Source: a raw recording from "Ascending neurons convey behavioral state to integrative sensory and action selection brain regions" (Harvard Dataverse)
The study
The authors screen ascending neurons, which project from the fly's ventral nerve cord to the brain, by imaging their axons while adult female Drosophila behave, tethered on a spherical treadmill.

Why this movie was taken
The collection has one video for each of 50 driver lines. Lines label different neurons and are not controls for each other. SS34574 split-Gal4 drives OpGCaMP6f (cyan, calcium) and tdTomato (red, activity-independent); whitish where both are bright. Top: side camera, fly facing right, scale unknown. Bottom: synchronized two-photon cross-section of the neck connective, about 0.14 µm/pixel horizontally. White outlines and magenta numbers 0 and 1 are burned-in axon ROI marks and can hide signal. It runs 0–9.97 s at 30 frames/s, but the two-photon image updates only about 4.3 times/s. No CO2 puff is recorded. It is seconds 36–46 of a compressed 150 s composite, chosen automatically from fluorescence traces, cropped and shrunk about twofold. Speckle is noise; black or warped margins are probably padding or motion correction. The fastest steps are barely resolved, and this is not dF/F, so no visible change does not mean no activity.

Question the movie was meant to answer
What does the fly do, and does the axons' calcium signal change in relation to it?

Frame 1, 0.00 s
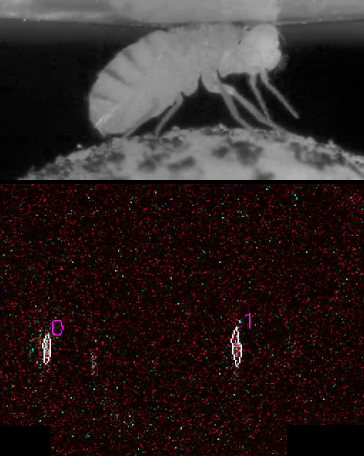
Ascending neurons carry reports from the ventral nerve cord, the fly's counterpart of a spinal cord, up to the brain. Their cell bodies and dendrites sit among the circuits that move the legs and abdomen, and their axons climb through the neck connective, cut here in cross-section. When such a neuron fires, calcium enters through voltage-gated channels and OpGCaMP6f brightens within a fraction of a second, then fades more slowly as calcium is cleared; tdTomato shows where the axon is regardless of activity. The tethered fly can turn the ball beneath it, so the recording asks whether these axons signal walking, resting, grooming or some other movement.

The fly is upright with several legs braced on the ball and its abdomen curved down until the tip is at or near the surface. One foreleg reaches forward with its tip clear of the ball, which could be a step, a reach or a held posture; one frame cannot tell. The two outlined axons, probably a left-right pair, give weak OpGCaMP6f signal barely above the noise, and fainter signal lies beside axon 0 and between the pair. Calcium is therefore probably low, though the outlines hide part of each axon and there is no earlier baseline to compare.

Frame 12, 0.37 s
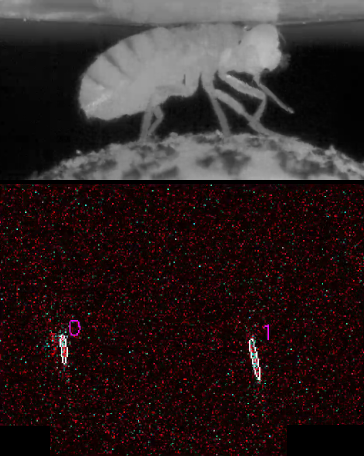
The fly is actively moving its legs, so the reaching foreleg of the first frame was not a held posture. Both forelegs sweep quickly up and forward past the head, off the ball, while the middle and hind legs brace the body. The abdomen tip then lifts clear, and by about 0.3 s a hind leg has unloaded and swung forward, followed by a changed middle-leg stance. This looks like searching for a foothold that turns into stepping. Local leg circuits in the ventral nerve cord probably drive these swings, but ball rotation is too slight to confirm walking.

The axons do not clearly brighten with OpGCaMP6f. As the legs reposition, both axon profiles shift and axon 1 lengthens and tilts, probably because the neck tissue moves or is stretched. The spot between them fades in both OpGCaMP6f and tdTomato, which suggests displacement out of the imaging plane rather than falling calcium. With about two new images here, a response still building could be missed.

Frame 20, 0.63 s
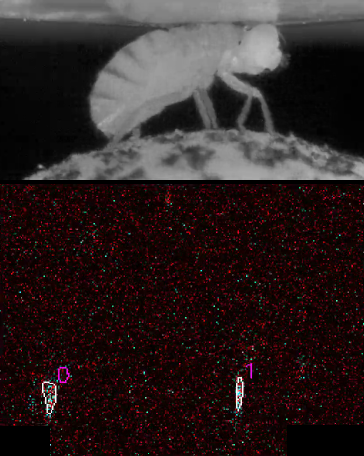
The fly now pushes off the ball as well as reaching over it. Between 0.37 and 0.47 s its loaded hind and middle legs sweep backward together while the tether holds the thorax, and the hind legs stretch far behind. The pattern on the ball shifts beneath them, so this is probably a propulsive stance stroke, but only a single one: from 0.50 s the ball rolls part of the way back toward the head as the middle legs come forward again, so this is not yet walking. One foreleg lifts, extends well forward by 0.53 s and is planted by 0.60 s. The abdomen bends steadily down until its tip is at or near the ball, so the abdominal muscles are working too.

The axons still show no clear rise in OpGCaMP6f. In the single new image, at 0.50 s, both jump the same way and axon 0 broadens, which suggests the effort displaces the neck connective. Faint spots appearing elsewhere are probably other tissue entering the imaging plane. One image cannot exclude a weak or delayed response.

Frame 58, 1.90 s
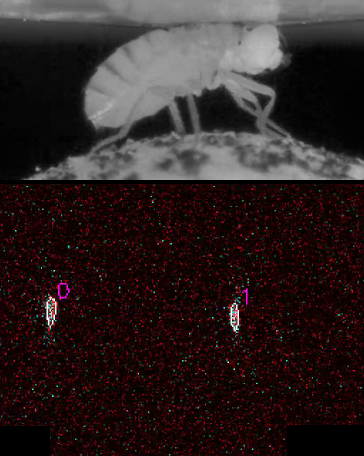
The fly is struggling with its legs and searching for a foothold rather than walking steadily. One foreleg stretches forward at head height by 0.83 s, when another leg is also flung up over the back. Both forelegs then reach off the ball at 1.07 s, come down by 1.27 s, and one lifts again past the head before both end crossed and low near the surface. The middle and hind legs keep bracing and repositioning. The ball only rocks slightly, with no sustained rotation, so the earlier case for propulsive stepping is weaker. The abdomen tip finishes clear of the ball.

Both axons travel together across the imaging plane, then back, then over again, probably because muscular effort or shifting organs push the neck connective. Their outlines change size too, yet OpGCaMP6f shows no clear rise that stands apart from tdTomato. Across roughly half a dozen new images, vigorous leg movement alone evokes no obvious strong calcium response, though a small one could be hidden by the motion and outlines.

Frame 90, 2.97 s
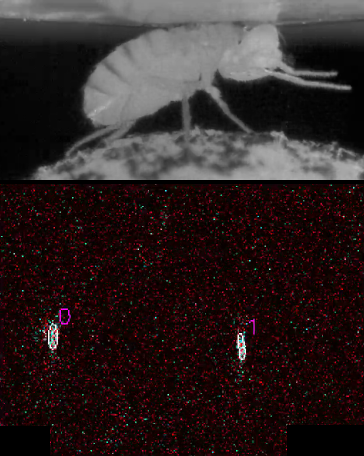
The fly has gone on searching with its forelegs and ends with both lifted together while the other legs support it. One foreleg flicks up past the head by 2.27 s, one points forward at 2.43 s, and both are back low near the ball at 2.60 s. By 2.80 s both are raised, and by 2.97 s they stretch ahead nearly parallel while the hind legs reach back. This could be a two-legged reach or the start of foreleg grooming, but no rubbing is visible. From about 2.2 to 2.7 s the ball turns slowly but steadily tailward under the middle and hind legs, the first lasting forward drive so far, and it nearly stops once both forelegs are held up.

Both axons shift together by 2.27 s and stay displaced, probably because the neck tissue moved. OpGCaMP6f looks slightly stronger relative to tdTomato inside the outlines at the end, but the difference is within the scatter of the earlier images. Across four new images, this still gives no convincing calcium response to foreleg reaching or to this slow push.

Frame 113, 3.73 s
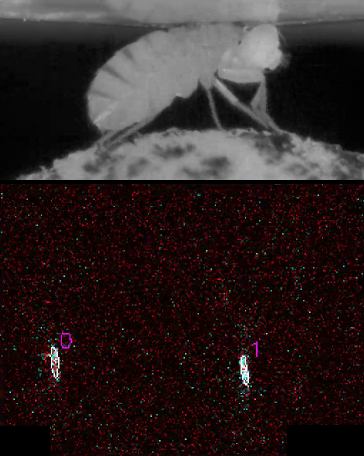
The fly has switched from searching to what looks like forward walking, and calcium now appears to rise in one axon. Both forelegs come down by 3.10 s, and one then swings past the head at 3.23 s while the other stays planted. Both are down again at 3.33 s and reach ahead at 3.47 s, then are down again by 3.73 s as a middle leg swings forward to join them. Patches on the ball travel steadily tailward and new ones arrive from the front, so stance legs are now driving the ball, probably under rhythmic leg circuits in the ventral nerve cord. This makes the previous lifted-foreleg posture more likely a reach than the start of grooming.

Axon 1 brightens with OpGCaMP6f step by step over the three new images and by 3.53 s is about half again as bright as its earlier average, while its tdTomato is only about a tenth higher. A depth change should alter both labels, so a real calcium rise at walking onset is the likeliest reading. Axon 0 shows no matching rise, although both axons shift together as effort moves the neck connective. A single onset cannot show that walking is the cause.

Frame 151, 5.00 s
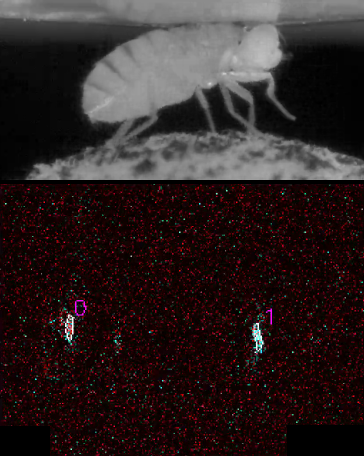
The fly walks forward faster than before, then halts and returns to reaching with one foreleg. The forelegs take turns reaching and bearing weight while the middle and hind legs change places, and from about 4.0 s the ball spins tailward two to three times as fast as in the preceding steps. By 4.57 s one foreleg stretches out level with the head while the other bears weight, and by about 4.65 s the drive is over: the ball rolls slightly back toward the head, then creeps. A foreleg is up beside the head at 4.80 s, and one hangs clear of the ball at 5.00 s with the abdomen lifted. Walking therefore gives way to searching for a foothold.

Axon 0 now brightens too. Its OpGCaMP6f climbs over the images at 4.00, 4.23 and 4.47 s, the fastest walking, and falls back by 4.70 s just after the ball stops. Its tdTomato rises less, so a brief calcium rise is probable, although movement may add to it. Axon 1 keeps its higher OpGCaMP6f throughout and does not fall when walking ends, so its signal is slower or more sustained. Both axons still move together, and spots carrying both labels come and go nearby, so depth also changes.

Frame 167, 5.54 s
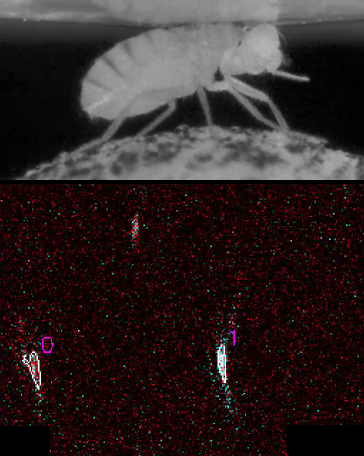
The fly makes one strong pull on the ball between bouts of reaching. A foreleg stretches forward at head height at 5.10 s and comes down by 5.17 s, and by 5.27 s the forelegs are drawn back beneath the thorax. The ball's pattern changes abruptly over this stroke, so the legs probably dragged it tailward, although the exact path is too fast to follow. By 5.37 s one foreleg is flung above the head, the other is planted well forward and a hind leg trails far behind. The raised foreleg then sinks slowly to head level and below while the ball barely moves, so walking has not resumed steadily.

Both axons jump and tilt together during the pull, then straighten and shift again, probably as effort moves the neck connective. Axon 1 stays rich in OpGCaMP6f although walking has stopped, while axon 0 is dominated by tdTomato by the second image. The two carried similar proportions of the labels at the start of the recording, so fixed unequal labelling does not explain the difference; a sustained calcium rise in axon 1 fits better. A tdTomato-rich neighbour beside axon 0 may also add to its outline. With two new images, any response to the pull itself could be missed.

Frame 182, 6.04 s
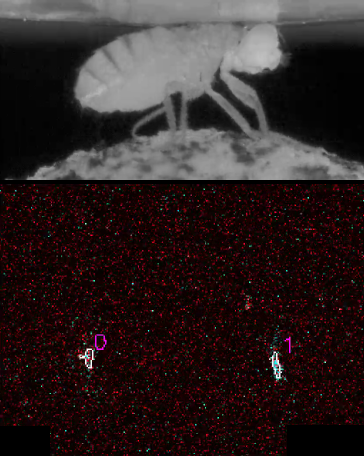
The fly turns its reaching into a step. The reaching foreleg is level with the head at 5.57 s, dabs down near the ball at 5.64 s, lifts again by 5.70 s and comes down well ahead by about 5.84 s, while a middle leg already stands far forward. The ball jolts briefly toward the head at about 5.6 s, then barely moves until the step. A hind leg unloads at 5.90 s and has swung forward under the body by 5.94 s. By 6.04 s the forelegs stand closer beneath the head and the ball's pattern has shifted tailward, so the planted legs have probably pulled it backward. The abdomen lifts and straightens over the same stroke. Foreleg contact may help release the hind-leg swing through load-sensing leg circuits, but one sequence cannot show that.

Both axons shift the same way twice and their outlines shrink. The first shift, by 5.64 s, comes with the foreleg dab and the jolt of the ball, so leg effort is enough to explain it, though abdominal or gut movement could contribute. Axon 1 stays richer in OpGCaMP6f than axon 0, with no clear rise in either. Nearby spots carrying both labels appear and fade, pointing to changing depth. Two new images could miss a response to the final stroke.

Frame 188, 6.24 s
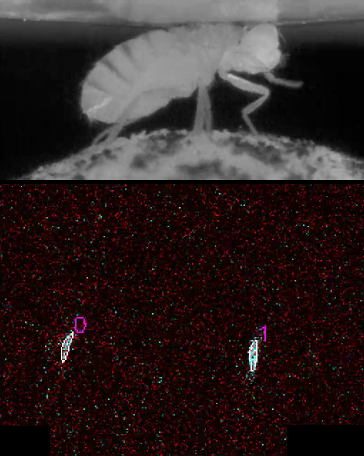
The fly has gone from a single step to fast, alternating stepping that drives the ball. Patches on the ball travel tailward through the interval as the loaded legs sweep back and the hind legs stretch out behind. One foreleg swings forward and reaches the surface by about 6.14 s, then flexes as it is drawn back. By 6.24 s the other foreleg is off the ball and extended ahead at head level. One foreleg pulling while its partner swings fits a renewed forward-walking bout, probably paced by coupled leg circuits in the ventral nerve cord. The abdomen curves down again as the legs push.

In the only new image, at 6.10 s, both axons move the same way and lengthen, again suggesting that the neck tissue is displaced. Axon 0 now contains about a third more OpGCaMP6f than just before while its tdTomato is unchanged, as happened during the fastest walking near 4.0–4.5 s. A small calcium rise at step onset is therefore plausible, but one noisy image cannot establish it. Axon 1 stays rich in OpGCaMP6f.

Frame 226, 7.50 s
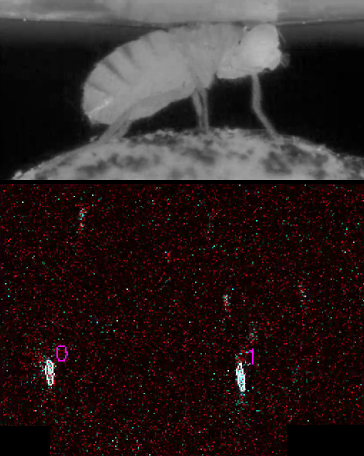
The fly breaks off fast stepping for a high foreleg reach, then takes further steps and settles on the ball. By 6.44 s one foreleg is planted ahead as a middle leg moves forward. The other foreleg stretches up and out by 6.67 s and is again above head level by 6.84 s, while the ball only rocks. By 7.07 s both forelegs are down and flexed beneath the head and a hind leg has swung forward under the abdomen. The legs then pull the ball sharply tailward until about 7.2 s; the hind leg is back and a foreleg reaches ahead again by 7.30 s. From about 7.33 s the fly stands and the ball is still.

Axon 0's OpGCaMP6f gain at step onset did not last: by 6.34 s it again shows mostly tdTomato, as a brief calcium rise would after stepping stops. Axon 1 also loses OpGCaMP6f gradually over the images from 6.34 to 7.04 s, during reaching, then regains it by 7.27–7.50 s after the new pull, while its tdTomato changes little. This looks more like calcium falling and rising than like a depth change, although spots carrying both labels at 7.50 s show that depth varies too. Axon 0 does not rise during that pull, so neither axon follows every stroke.

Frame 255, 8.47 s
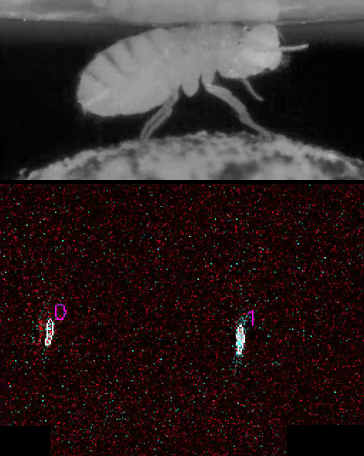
The fly goes from standing into a full leg repositioning and ends reaching with both forelegs. It holds still until about 7.77 s, then lifts one foreleg by 7.84 s and raises it above head level by 8.00 s. One middle leg has swung forward by then and its partner by 8.14 s; the hind legs follow and both are under the body by 8.44 s. The ball turns tailward only briefly, from about 7.8 to 8.05 s, then rolls back toward the head as the legs gather forward, so this is not forward walking. In steady fly walking, partner legs alternate and swings usually pass from back to front; this front-to-back gathering looks more like a shuffle for footing, though brief steps could be missed. The abdomen lifts as support shifts to the middle and hind legs.

Both axons jump together by 8.00 s and shift further by 8.44 s, while the nearby double-labelled spots disappear, again suggesting tissue displacement. Axon 1 stays rich in OpGCaMP6f through standing and shuffling, so its signal does not track stepping alone. Axon 0 holds a little more OpGCaMP6f at 7.74 and 7.97 s, the first of these images taken while the fly still stands, and ends mostly with tdTomato. These changes therefore do not follow movement closely.

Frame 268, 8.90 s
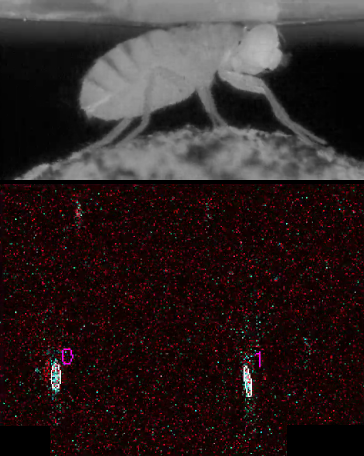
The fly turns its two-legged reach into another burst of pushing. By 8.60 s one foreleg folds beneath the head and its tip comes down close to the middle legs by 8.67 s, while the other still points ahead. Both bear on the ball at 8.77 s, lift together at 8.84 s, and by 8.90 s foreleg support is back well ahead. The hind legs extend behind, and the ball begins to turn tailward from 8.67 s. Since the ball keeps turning with both forelegs raised, middle and hind legs are probably driving it. Lifting the forelegs together is unlike steady fly walking, where they normally alternate, so this looks more like effortful scrambling.

Both axons are displaced the same way in each of two new images. Axon 0 contains more OpGCaMP6f by 8.90 s, with a smaller change in tdTomato, as at the earlier step onset. Axon 1 meanwhile holds less than before, so the pair becomes alike from both directions. A small calcium rise in axon 0 is plausible as pushing begins, but spots carrying both labels appear elsewhere in the connective, so changing depth may contribute.

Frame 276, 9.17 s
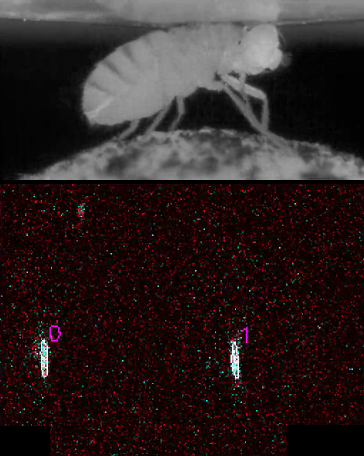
The fly turns its scramble into a real forward step, with its forelegs now taking turns. Both stand well ahead on the ball until about 8.94 s. One then lifts, swings up to head level by 9.04 s and is planted ahead by about 9.1 s, while its partner stays down and is drawn back beneath the head. The middle legs sweep back close together toward the abdomen and the ball's patches travel tailward, so these stance legs are probably supplying much of the push. By 9.17 s one middle leg has swung from under the abdomen to a foothold well ahead, leaving its partner behind, so the middle legs now alternate too. This fits coupled left and right leg circuits in the ventral nerve cord, with the middle pair falling into step after the forelegs.

In the single new image, at 9.14 s, both axons shift together and lengthen, again suggesting neck displacement. Axon 0 gains further OpGCaMP6f and axon 1 recovers, so the pair is alike and both are bright while the ball is being driven. Their tdTomato also rises somewhat and nearby spots fade, so depth changes contribute, but a calcium rise in axon 0 during pushing is probable.

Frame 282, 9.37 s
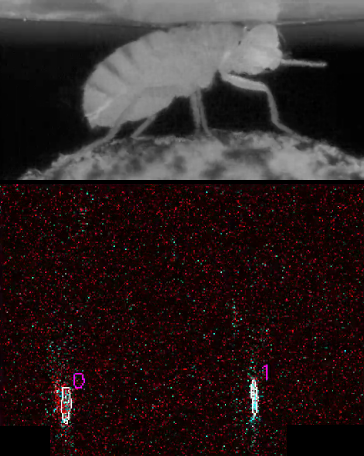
The fly speeds into rapid alternating steps, so the forward walking has continued rather than ending with one step. One foreleg swings to head level by 9.20 s and is planted ahead by 9.27 s. Its partner is already stretched forward by 9.30 s, and by 9.37 s the two have probably swapped again, too fast to follow fully. A middle leg lifts by 9.20 s and swings forward, then a middle leg sweeps steadily back while planted as the ball turns tailward beneath it. Reciprocal coupling between left and right leg circuits probably sets this rhythm.

In the one new image, at 9.37 s, both axons shift far in the same direction and axon 0 again shows mostly tdTomato while axon 1 stays rich in OpGCaMP6f. Axon 0's gain is lost while stepping continues, so it does not simply follow walking. However, signal in both labels now lies outside its outline, so the axon may have been displaced from the marked region; this image is weak evidence either way.

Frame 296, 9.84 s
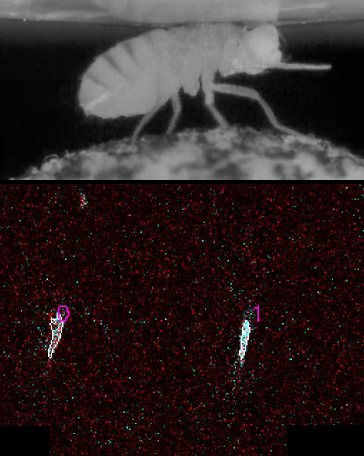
The fly breaks its alternating steps and gathers its legs forward, then raises its forelegs while the middle legs take the load. The swinging foreleg drops by 9.44 s, and by 9.54 s the middle legs have swung far forward beneath the head. The tailward drive ends at about 9.5 s and the ball then rolls back toward the head until about 9.75 s, so walking has stopped and reversed briefly; the legs reaching forward may carry the ball with them. Two foreleg tips show above head level by 9.77 s, and one sinks to head level by 9.84 s as a hind leg comes in under the abdomen. The leg planted well ahead arises behind the foreleg base, so it is probably a middle leg. This fits scrambling for footing better than sustained walking.

Both axons swing back together, reversing the last displacement. Axon 0's OpGCaMP6f is high again at 9.60 s, just after the drive ends, then lower when its profile broadens and tilts at 9.84 s. This could be calcium outlasting the stepping bout, but its outline changed greatly between images. Axon 1 stays rich in OpGCaMP6f throughout.

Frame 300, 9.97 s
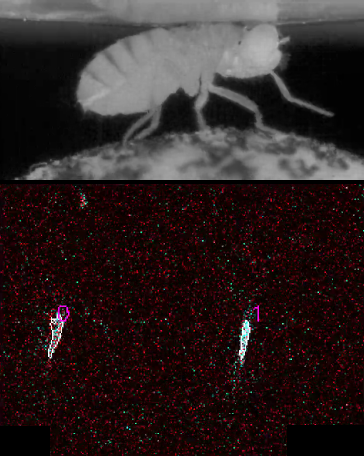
The fly braces with its middle and hind legs while its forelegs paddle free in the air. The forelegs change posture almost every thirtieth of a second: one rises above the head at 9.87 s, both drop and cross or overlap beneath it at 9.90 s, and they point forward side by side at 9.94 s. By 9.97 s one reaches down and ahead, still clear of the ball. A hind leg and the middle legs draw back, but the ball beneath them hardly turns, so they seem to slip or scrape over its surface rather than drive it. Searching for a foothold is the likeliest explanation; the close foreleg pairing could be a brief rub, but no sustained grooming is visible.

The two-photon image has not updated, so the axons' response to this paddling is unknown. Over the ten seconds, axon 1's OpGCaMP6f rose as forward walking began and stayed mostly high afterwards, without a matching tdTomato change, which points to a sustained calcium rise. Axon 0 gained signal briefly in several, but not all, driving bouts and sometimes outside them, so its link to walking is only suggestive. Small or brief responses remain possible.

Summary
Ascending neurons carry signals from the ventral nerve cord, which contains the leg circuits, to the brain. OpGCaMP6f reports calcium in their axons, and tdTomato marks the axons regardless of activity.

The fly braces and reaches from 0.00 s, pushes once at about 0.4 s, then searches for footing with its forelegs. The ball turns slowly tailward from about 2.2 s, pauses as both forelegs are lifted by 2.97 s, then turns under forward walking from about 3.0 s that is fastest at 4.1–4.4 s and ends by about 4.65 s. One strong pull near 5.3 s and fast stepping at 6.0–6.27 s follow. After reaching, another pull at 7.0–7.2 s and a brief stand at 7.33–7.77 s, the fly repositions its legs, scrambles by 8.9 s and steps until about 9.45 s. It ends braced, with its forelegs paddling and the ball nearly still.

Both axons repeatedly move together, probably because effort displaces the neck. Axon 1 gains about half again in OpGCaMP6f from about 3.3 s, as walking begins, and stays mostly high. Axon 0 gains signal briefly at 4.0–4.5 s, near 6.1 s, at 7.7–8.0 s, at 8.9–9.14 s and at 9.6 s.

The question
The movie answers this partly. The behaviour is fairly clear: foreleg reaching (2.97 s), forward stepping (3.0–4.6 s, 6.0–6.27 s, 8.9–9.45 s) and scrambling (8.47–8.90 s, 9.5–9.97 s), with only brief standing.

A calcium rise is likely in axon 1. Before 2.9 s it holds no more OpGCaMP6f relative to tdTomato than axon 0; afterwards nearly every image exceeds all earlier ones, while its tdTomato is only about a tenth higher and the difference is not tied to where the axon lies. Depth change or unequal labelling does not easily produce this. It begins with walking but persists through standing and reaching, with dips near 7.0 and 8.7–8.9 s, so it may report a sustained behavioural state rather than single steps. Axon 0's gains fall mostly in driving bouts, but not at 7.04 s, and one occurs during standing (7.74 s); a walking link is only suggestive. One onset, slow imaging and little rest mean the movie cannot show that walking causes either change.

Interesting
1. Axon 1 rises and stays high, while axon 0 changes only briefly. In other connective recordings, left and right axons of the moonwalker neurons were strongly correlated (PMC6197219), so a one-sided signal would be notable; it could reflect turning, load on one side, or two different cell types. Confidence in the difference is high, in calcium as its cause moderate. Volumetric imaging with motion-corrected OpGCaMP6f/tdTomato ratios, through long rests and turns, would test it.

2. The axons shift together by several micrometres during effort, including by 5.64 s, with only a foreleg dab and a jolt of the ball. Legs, abdomen or gut may push the connective. Confidence in the shift is high, in its cause low. Tracking tdTomato displacement against abdominal bending, leg force and gut movement, then restraining the abdomen, could separate these causes.

3. Several tailward drives end with the ball rolling back toward the head (about 0.5, 4.7, 8.1 and 9.6 s) as the fly reaches or gathers its legs forward. The fly may drag the ball forward when it loses its footing, or the ball may rebound. Middle and hind legs also probably drive the ball alone at 8.84 s, with both forelegs raised. Confidence in the reversals is high, in their cause low. Multi-camera three-dimensional tracking while changing ball height, and silencing leg load sensors, would test whether lost contact triggers them.

